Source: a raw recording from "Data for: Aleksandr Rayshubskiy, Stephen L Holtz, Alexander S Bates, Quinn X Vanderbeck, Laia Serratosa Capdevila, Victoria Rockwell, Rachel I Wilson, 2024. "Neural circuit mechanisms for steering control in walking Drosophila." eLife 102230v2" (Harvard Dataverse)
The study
The deposit holds 177 two-photon trials of the Drosophila central complex from four experimental and four control flies. Labels suggest that puffs (presumably ATP) were meant to activate P-EN1 neurons through the ATP-gated channel P2X2 while E-PG compass neurons were imaged; this is inferred.

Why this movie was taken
It is one control trial (fly 03, trial 9), inferred to carry P2X2 without a P-EN1 driver, in a living fly probably tethered on a ball. Top: green is channel 1 (inferred GCaMP6f in E-PG neurons), magenta is the red detector (source unknown). Bottom: green dF/F of the same field, black-red-yellow-white for 0 to 1.0, relative to each pixel's 20th percentile. 250 frames, 0.2421 s each, 0 to 60.5 s. Inferred puffs at 1.5, 10.9, 18.5, 26.7, 34.8, 42.5, 50.0 and 58.0 s; substance, dose and site are not recorded. Each frame averages 3 volumes of 16 planes, so depths overlap; smoothed, no motion correction, so brain movement can change dF/F. In dim recordings, scattered dF/F mottling can be mostly noise. Neuropil, orientation and scale are unknown; walking is not shown.

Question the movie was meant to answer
Without the P-EN1 driver, does the green signal change over the trial or around the puffs, and if so where and when?

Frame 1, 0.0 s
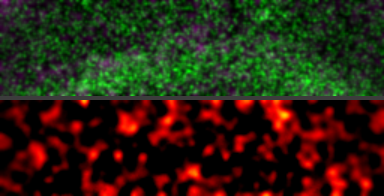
E-PG neurons hold the fly's sense of heading: known from other work, each links a wedge of the ellipsoid body to a glomerulus of the protocerebral bridge, and recurrent excitation with broad inhibition keeps one bump of activity in the ring, which appears as one peak in each half of the bridge (PMC5440168). P-EN1 neurons take that bump plus turning signals and feed back to E-PGs with an offset, pushing the bump around as the fly turns. ATP opening P2X2 in P-EN1 cells should therefore depolarise them and drag or re-seat the bump. In this inferred control no driver puts P2X2 into P-EN1, so puffs should move it only through leaky expression, native purine receptors, mechanical disturbance or the fly's own turning.

Now, 1.5 s before the first inferred puff, the presumed E-PG neuropil is dim: GCaMP6f is somewhat stronger in a broad, low arch with denser flanks, possibly bridge or another neuropil, but no glomeruli or wedges resolve. The dF/F is scattered in small patches, as strong outside the arch as within it, so I cannot identify a compass bump. Photon noise probably dominates; a quiet or weakly labelled E-PG population would look alike. Other trials from this deposit also open with a slightly dim GCaMP6f channel, probably because recording has only just started, so this first frame is a poor baseline on its own.

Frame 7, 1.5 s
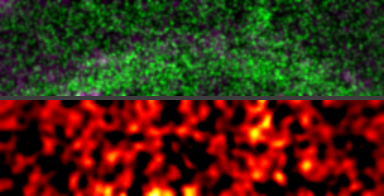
The E-PG population shows no organised change up to the first inferred puff. A heading bump should hold its place or slide smoothly, and GCaMP6f decay, over hundreds of milliseconds, should carry real activity across neighbouring 0.24 s frames. Instead most dF/F patches are replaced from one frame to the next, inside and outside the arch, as photon noise would be. The mottling is denser than at 0.0 s only because the first frame was about 10% dimmer in GCaMP6f over the whole field. The red detector did not dim with it and the brain did not move enough to explain it, so this is probably a start-of-recording effect, not E-PG firing. The bright patches along the arch's cut-off base lie at the edge of the field, where small changes in tissue position alter dF/F, so they are not evidence of activity.

One small spot above the arch, on one flank, keeps its place and brightens at about 0.7 s and again now. It is probably a labelled neurite or cell body. Its flicker does not carry over from frame to frame, so counting noise explains it better than focus or calcium. Since it flickered before the puff, its present brightness cannot be credited to ATP.

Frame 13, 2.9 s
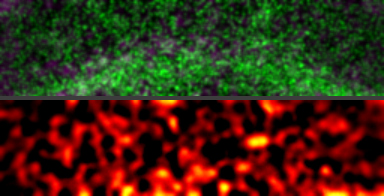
The presumed E-PG population shows no detectable response in the 1.4 s after the first inferred puff. ATP gates P2X2 within milliseconds, and GCaMP6f rises over tens to hundreds of milliseconds, so a strong P-EN1 drive onto E-PGs should have appeared by now as a peak lasting several frames. Instead the arch keeps its shape and brightness, and the dF/F patches still turn over frame by frame on and off it. The compact patch now at the arch's upper margin is absent one frame earlier, so it is no better evidence of firing.

This fits a control lacking P2X2 in P-EN1, but weakly: no resting heading bump is resolved either, so a small shift could be missed, and ATP delivery is unconfirmed.

The small spot above the arch stays in place through most of these frames and is fainter now. That persistence favours a labelled neurite or cell body, with focus, noise or weak calcium changes altering its brightness.

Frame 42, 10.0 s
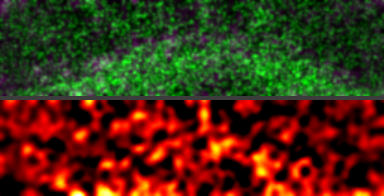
The presumed E-PG population stays without a detectable response through 8.5 s after the first inferred puff. This extends the negative result from fast P2X2 gating to slower routes: ATP spreading through tissue, its breakdown to adenosine, or glial signalling could act over seconds, but the arch shows no sustained rise, fall or travelling peak. Its dF/F patches keep changing place, whereas a bump held in place for several seconds should have recurred.

Several patches now lie along the arch's crown and one flank, where the neuropil is slightly brighter. Similar patches lie off the arch, and the brain has kept its position so far, so noise explains them better than movement or E-PG firing. They also precede the second puff and belong to its baseline.

The small spot above the arch keeps its place and brightens again around 6.3 s, with no puff then, supporting a fixed labelled structure whose flicker is not puff-driven.

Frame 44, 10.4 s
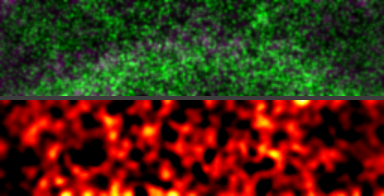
The presumed E-PG population shows no sustained activity in the last half second before the second inferred puff. The patches along the arch's crown and flank at 10.0 s have largely broken up by 10.2 s. A compact patch then appears farther out on the same flank and is gone by 10.4 s. A heading bump, kept going by recurrent excitation, should persist or slide to neighbouring E-PG cells, and these patches do neither. Equally bright ones come and go off the arch. This strengthens the noise reading of the 10.0 s patches, although a very brief GCaMP6f transient could also fade within a frame or two.

The small spot above the arch is visible again at 10.2 s and clearer now, with a modest dF/F rise at the same place. This is another brightening without a puff, so the spot's unprovoked flicker is part of the baseline for judging the puff at 10.9 s.

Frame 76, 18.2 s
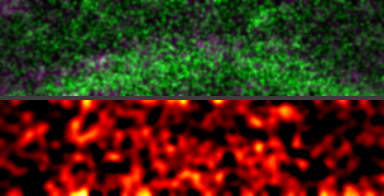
The presumed E-PG population shows no detectable response to the second inferred puff, from 0.8 s after it until just before the third. In the ring attractor described from other work, a bump moved by P-EN1 input can stay at its new place after the input ends, so it should have recurred across these frames. Instead, a cluster of dF/F patches on one flank of the arch at 13.1 s has rearranged by 14.3 s, and the arch keeps its shape and overall brightness. Neither half of the arch changes by more than about 2% after the puff. Two puffs without a visible effect fit the absence of P2X2 in P-EN1, but low signal could still hide a small shift.

The spot above the arch remains throughout, compact at 13.1 s and more spread out at 15.6 s and now. The labelled structure is probably unchanged: its brightness and outline vary about as much as photon noise would make them and do not carry over between frames. It also brightened before the puff, so I cannot link it to ATP.

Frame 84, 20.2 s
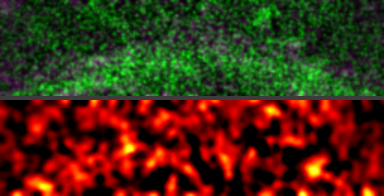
The presumed E-PG population shows no convincing response in the 1.7 s after the third inferred puff, but the brain itself starts to move. The arch and the tissue seen by the red detector begin to slide together, slowly, toward the side where the labelled spot lies, and by 20.2 s they have moved by nearly half a percent of the field's width. Calcium cannot displace both detectors' structures, so this is tissue movement. It starts within about a second of the puff, before or after, so a mechanical effect is possible. The first two puffs did nothing similar, which makes the fly's own movement or slow settling at least as likely.

The closest candidate for E-PG firing is one flank of the arch, where dF/F patches occupy roughly the same region at 18.5, 19.0 and 19.2 s, strongest at 19.0 s. They change shape and position within the flank and have mostly dispersed by 19.4 s, and they were already present at the inferred puff time, so noise on a slowly moving neuropil is likelier than P-EN1 drive. A compact patch now lies on the opposite flank. It was absent at 19.9 s, so only persistence would make it a candidate for a relocated bump.

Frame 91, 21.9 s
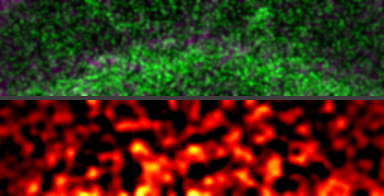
The presumed E-PG population still shows no sustained response 3.4 s after the third inferred puff, while the slow outward slide of the brain starts to shape the dF/F. The flank patch at 20.2 s is split and displaced outward at 20.4 s and gone by 20.7 s. Another brightens close by at 21.6 s but is lost by 21.9 s, so neither shows the persistence expected of a relocated bump.

From 20.4 s on, dF/F tends to line the arch's outer margin, most clearly at 21.6 s, when a broken band runs from flank to flank. A compass bump, confined by broad inhibition, should occupy one sector per ring or half-bridge. A bright neuropil sliding outward instead raises dF/F along its whole leading edge, and both detectors show the tissue now displaced by about half a percent of the field's width. The labelled spot has moved outward with it. The band is weaker at 21.9 s, when frame noise dominates again, but the displacement has not reversed.

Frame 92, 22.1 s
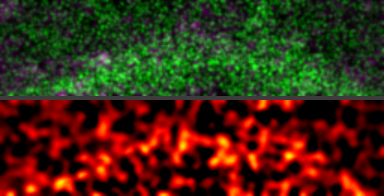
The presumed E-PG population shows no sustained change 3.6 s after the third inferred puff. The dF/F patches low in the middle of the arch at 21.9 s are mostly gone one frame later, and others have appeared nearer the crown and on both flanks. GCaMP6f decays over hundreds of milliseconds, so strong calcium signals should have left a fading trace in the same processes. A compass bump turning with the fly would slide as one peak, not break into several separate ones.

Dimming along the arch's central base while patches appear higher is what the continuing outward slide of the brain should produce, and both detectors show that the tissue is displaced now. Individual patches are mostly noise laid over this. The spot above the arch looks fainter and more diffuse, but its brightness varies this much between frames throughout, so the change says nothing about E-PG activity. Weak firing could still be hidden.

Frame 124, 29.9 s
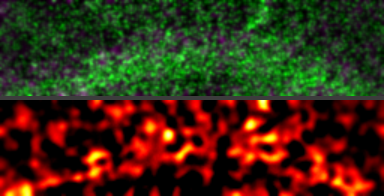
The presumed E-PG neuropil appears to brighten along the whole arch, but the main event is a slow displacement of the brain. The arch, the processes above it and the red-detector tissue slide outward together, farthest at about 26.7 s, by about 1.5% of the field's width from where they lay before 18 s, and then start back. The dF/F band follows this course: it is clear by 22.4 s, present in every frame from then on, strongest from about 24 to 29 s, and more broken at 29.9 s. Sliding the resting arch outward by the amount the red detector shows reproduces most of the pattern, including low dF/F beneath the band and the bright patch where the spot above the arch has moved. A heading bump should fill one sector per ring or half-bridge, not follow every edge.

Once the shift is allowed for, the arch is only about 4% brighter at 24–29.5 s, and the red detector rises by nearly as much, so a broad E-PG calcium rise is not needed. One crown sector near the foot of the neurite stays about 9% brighter, with little change in the red detector, so a small local calcium rise or a change in depth remains possible.

The band predates the fourth inferred puff at 26.7 s, so this puff cannot have started it. The movement turns back close to this puff, but it began near the third, so the timing may be coincidence.

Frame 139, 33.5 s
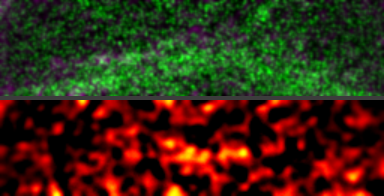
The presumed E-PG neuropil keeps its flank-to-flank dF/F band because the brain is still displaced and is returning gradually. Both detectors show the outward displacement shrinking from about half its maximum at 29.9 s to a small remainder at 33.5 s. The band weakens with it: it follows the arch at 30.6 s with low dF/F beneath, looks scattered at 31.1 s because noise nearly matches it, fills more of the crown and one flank at 31.6 s, and is barely detectable now. This is one slow movement lasting many seconds, not a series of separate activations. Its cause is unknown; posture, gut or proboscis movement, or slow settling would all fit. It comes well after the fourth inferred puff, and nothing in it requires P-EN1 drive.

The neurite above the arch drifts back with the tissue. Its look as a spot at 31.1 s and a strand at 31.6 s is within the noise.

By 33.5 s, dF/F is concentrated along the central crown, closer to the single sector expected of a bump. It only partly overlaps the compact patch of 33.0 s, however, and its brightest part was weak one frame before, so sustained E-PG firing is unproven. This patch precedes the fifth puff and belongs to its baseline.

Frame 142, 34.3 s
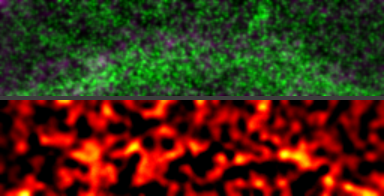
The presumed E-PG population does not hold the central-crown activity of 33.5 s, which weakens its reading as a heading bump. The patch has broken into separate spots by 33.8 s and is scattered along the arch by 34.0 s. Recurrent excitation should keep a bump whole or slide it to neighbouring cells, and GCaMP6f should fade more gradually, so noise is likelier than sustained firing. A compact spot just above one flank at 34.0 s lasts only one frame.

At 34.3 s, dF/F again forms a broken band on both flanks and the crown, following the outer margin of one flank with low dF/F beneath it. The brain has not yet fully returned from its long outward slide, so this is probably the last of the same movement pattern, sharpened by noise, and not a new brain shift or a broad calcium rise. The neurite is again a strand reaching toward the arch, but this outline comes and goes at random and is weak evidence. The band comes about 0.5 s before the fifth inferred puff, so a similar one afterwards could not by itself be credited to ATP.

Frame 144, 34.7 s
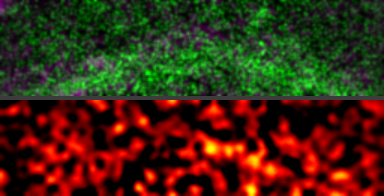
The presumed E-PG population does not sustain the flank-to-flank brightening of 34.3 s. The band has broken into scattered dF/F patches one frame later, faster than strong GCaMP6f signals across the neuropil should decay. The brain is close to its earlier position again, so what remains of the movement pattern is weak and noise in single frames can hide or sharpen it. The neurite above the arch looks like a strand, then a spot, then diffuse, as counting noise on an unchanged process would make it look. At 34.5 s, a small patch on the opposite flank is bright in both detectors, so calcium alone is a poor explanation for it.

By 34.7 s, dF/F forms a chain from the crown down the flank beneath the neurite, with little on the other flank. This is more one-sided than the earlier bands, but it was not there as a chain one frame before, so only persistence would make it a candidate bump. It appears at about the time of the fifth inferred puff, too close to assign to ATP.

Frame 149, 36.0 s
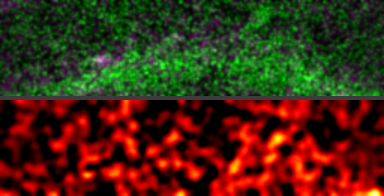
The presumed E-PG population shows no sustained response in the first 1.2 s after the fifth inferred puff, when fast P2X2-driven input should be visible. The crown-to-flank chain of 34.7 s, the candidate bump, is reduced by 35.0 s to one compact patch low on that flank, and even this is lost by 35.2 s. Patches return to the same flank at 35.5 and 36.0 s, but in different places and with a diffuse frame between them, so they look more like noise than a peak held by recurrent excitation. Neither half of the arch rises by more than about 2%.

The strongest dF/F is at the arch's cut-off ends: at the far flank's base at 35.0 s, then at the opposite base at 35.5 and 36.0 s. As the brain settles back from its earlier slide, more neuropil lies at this edge of the field and its dF/F rises, with noise deciding which part is brightest. The return is gradual and shows no step at the puff, so the puff does not appear to move the tissue. The small patch bright in both detectors reappears beside the far flank at 35.2 and 36.0 s; it is probably a fixed structure that noise hides in other frames.

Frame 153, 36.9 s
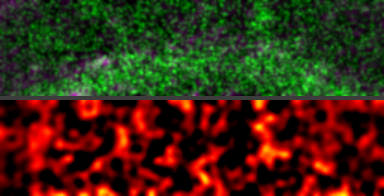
The presumed E-PG population still shows no sustained response 2.1 s after the fifth inferred puff, when a bump re-seated by P-EN1 input should have settled and persisted. dF/F patches on the flank beneath the neurite move about between 36.0 and 36.4 s; those at 36.7 and 36.9 s partly overlap, but this brief overlap on a flickering background is weak evidence of E-PG firing.

The neurite is a steady structure, a rounded bright end with a thinner stalk that tapers toward the arch. At 36.2 s the stalk shows as a strand with dF/F running down it, at 36.4 s it is hard to see, and by 36.9 s the end is brighter above a similar chain. These changes are not shared between end and stalk and do not last into the next frame, so noise explains them better than calcium or refocusing. The stalk makes it likely that the process joins this neuropil; the rounded end could be a cell body or a fibre bundle turning out of the imaged depth.

The far-flank structure bright in both detectors looks blurred after 36.0 s and compact again now, and the brightening along the cut-off base changes place, both also within the noise.

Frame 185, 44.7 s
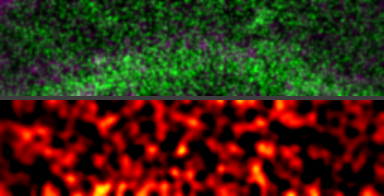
The presumed E-PG population shows no convincing response 1.0 and 2.2 s after the sixth inferred puff, and neither half of the arch rises by more than about 3%. The strongest change comes before the puff: at 39.6 s, GCaMP6f and dF/F rise at the far flank's cut-off base and on the lower flank beneath the neurite. By 40.8 s, dF/F is strongest low in the arch's centre. The brain has by now settled slightly to the inner side of its earlier position, opposite to the long slide, which brings more neuropil to the cut-off base and favours low dF/F patches there. Edge movement and noise are therefore likelier than a bump jumping between sites. The neurite's change from a spot at 38.1 s to a strand at 40.8 s is within its usual flicker.

The nearest thing to a recurring peak is that low central region, bright at 40.8 s, weaker at 42.0 s and compact again at 43.5 s. The 40.8 s patch stands out for only one frame, and the later ones lie at somewhat different spots where baseline GCaMP6f is dim and small light changes give large dF/F. The region has largely faded by 44.7 s, so it is weak evidence for either P-EN1 drive or a stable heading bump.

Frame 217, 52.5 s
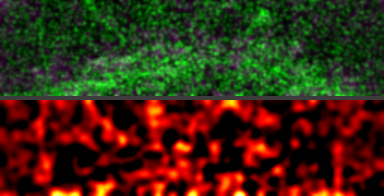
The presumed E-PG population shows no sustained response 1.3 and 2.5 s after the seventh inferred puff, at 50.0 s, and neither half of the arch changes by more than about 1%. The nearest candidate, a compact dF/F patch low on the arch's far flank at 51.3 s, lasts one frame, unlike a bump re-seated by P-EN1 input. A low patch near the arch's centre at 47.4 s holds for about three frames, 0.7 s, long enough for a weak calcium transient, but it precedes the puff, and a short run like this also arises by chance in so noisy a recording.

What stands out now is fine structure. A thin strand runs toward the arch above the far flank, roughly opposite the known neurite, with matching dF/F. Fainter traces lie there at 45.9 and 48.6 s. It is another labelled process that has been there at the same mean brightness, dim enough that single frames often miss it, so the puff did not recruit it. With the neurite on the other side it suggests paired tracts converging on the neuropil. The brain stays slightly to the inner side of its starting position, which keeps the arch's cut-off base bright in several places; no new shift is seen.

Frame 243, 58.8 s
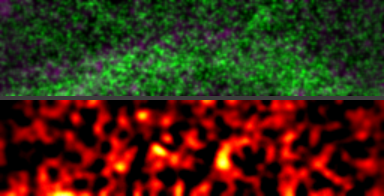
The presumed E-PG population shows one candidate response 0.8 s after the eighth inferred puff, but a single sampled moment cannot establish it. A compact dF/F patch lies within the arch, between its centre and the flank beneath the neurite. The GCaMP6f signal there rises little above the surrounding neuropil, and the site was weak in the frame before. Strong P-EN1 drive could produce one confined peak, yet almost the same site was bright at 53.5 s with no puff, then faded. At 57.8 s, just before this puff, similar patches already lay on either side of it. Noise therefore remains likelier, unless the patch now persists.

The brain has begun to slide outward again, as it did earlier, starting at about 55.5 s, some 2.5 s before the eighth puff, so this puff did not start the movement. Over the same frames the neurite looks compact at 54.7 s, a strand at 55.6 s and again now, and the far-flank strand of 52.5 s is not seen at 53.5 s. Such changes are no larger than elsewhere and do not follow the slide, so noise on two steady processes explains them.

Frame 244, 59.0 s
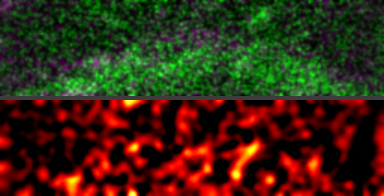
The presumed E-PG population does not hold the 58.8 s candidate in place, 1.0 s after the eighth inferred puff. The compact dF/F patch has given way to an elongated one slightly farther toward the flank beneath the neurite, where part of the arch was dark one frame earlier. A bump driven by P-EN1 input could slide this way, but slow GCaMP6f decay should leave a fading trace behind, and the first site has dropped to background within one 0.24 s frame. The brain hardly moves between the two frames and the other bright patches have rearranged too, so photon noise is the likeliest cause.

The new patch slants roughly in line with the neurite, now compact again, and lies over neuropil that is slightly brighter in both detectors. Calcium alone would not brighten both, and chance alignment with the neurite is easy among so many patches. Only persistence here, or continued smooth travel, would strengthen the case for E-PG firing.

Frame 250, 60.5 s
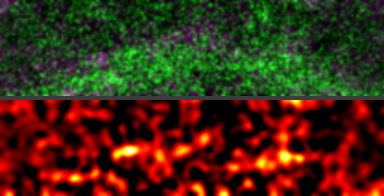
The presumed E-PG population ends the trial without a convincing response, 2.5 s after the eighth inferred puff. The slanted patch of 59.0 s neither persists nor travels smoothly: by 59.3 s the strongest nearby dF/F is higher, in line with the neurite, and it is gone at 59.5 s. The neurite still varies between strand and spot, as noise on a steady process would make it.

The dF/F now tends to line the arch's outer margin again. One site on the far flank's upper margin recurs in most of these frames, though missing at 60.0 s, and at 60.5 s a bright patch joins it on the opposite flank. Paired peaks would suit a heading bump in the bridge, but both detectors show the brain still sliding outward, as in the earlier long episode, and a sliding arch brightens along its edge. Movement therefore explains them better.

Over eight puffs, neither half of the arch changes by more than about 3% in the following 2 s once movement is allowed for. In a trial from the same deposit with P2X2 in P-EN1 cells, one flank rises 17–25% after each of five puffs. The lack of response here fits P-EN1 cells lacking P2X2, but the unresolved resting bump and unconfirmed ATP delivery leave small effects untested.

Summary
E-PG neurons represent heading as a bump of activity, held by recurrent excitation and broad inhibition in work elsewhere (PMC5440168). P-EN1 input shifts this bump, so ATP opening P2X2 in P-EN1 cells should move it. In this inferred control, the presumed E-PG neuropil stays a dim arch and no bump is resolved: dF/F patches turn over from frame to frame, on and off the arch, with no carry-over in any sector, as photon noise would. The one organised event is a slow movement of the brain. From about 18 s the arch, the processes above it and the red-detector tissue slide outward together, reach about 1.5% of the field's width at 26.7 s, and return over the next 10–15 s. A dF/F band follows the arch's leading edge meanwhile, hinted at from 20.2 s, present in every frame from 22.1 to about 33 s, and gone soon after 34.3 s. A smaller outward slide starts at about 55.5 s and lines the arch again at 59.5–60.5 s. Single-frame candidates at 33.5, 34.7, 58.8 and 59.0 s do not persist. The labelled processes above the arch are steady; their changes between spot and strand are noise.

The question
The green signal changes over the trial, most clearly along the whole arch at 22–33 s, but mainly because the tissue moved. Sliding the resting arch by the shift seen in the red detector reproduces most of that pattern. Once the shift is allowed for, the arch is about 4% brighter in GCaMP6f at 24–29.5 s and nearly as much brighter in the red detector. No change follows the puffs: neither half of the arch changes by more than about 3% in the 2 s after any of the eight. The same measure finds a 17–25% rise of one flank after each of five puffs in an experimental trial with P2X2 in P-EN1 cells. A 20% rise in one sector lasting 1.5 s would almost always have been detected here, and a 10% rise about two times in three. This fits P-EN1 cells lacking P2X2 and argues against a large off-target effect. Smaller or briefer responses could be missed, no resting bump is available to be shifted, and ATP delivery is unconfirmed.

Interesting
1. The long brain slide begins within about a second of the third inferred puff and reverses near the fourth. The other puffs show no such relation, and the second slide starts before the eighth. Posture, gut or proboscis movement, or slow settling, could cause it; a mechanical effect of the puff is not excluded. I am very confident it is movement and unsure of its cause. Fly video and puffs of plain saline would separate these.

2. Two labelled processes converge on the arch from opposite sides, one with a rounded end and a stalk tapering into the arch, the other a plain strand. They could be E-PG cell-body fibres or paired tracts. Both are present in averages from every part of the trial, so they are real; whether the rounded end is a cell body or a bundle turning out of the imaged depth is unknown. A slow high-resolution stack or single-cell labelling would test this.

3. Fly 03 shows no bump here or in its trial 5, whereas one fly 04 control trial has some activity that lasts over several frames. Dim GCaMP6f hiding the bump is likelier than E-PG cells being silent, with moderate confidence. One crown sector near the foot of the neurite stays about 9% brighter at 24–29.5 s and could be weak calcium activity or a change in depth. Brighter indicator, ball tracking and a calcium-insensitive label in the same cells would decide.

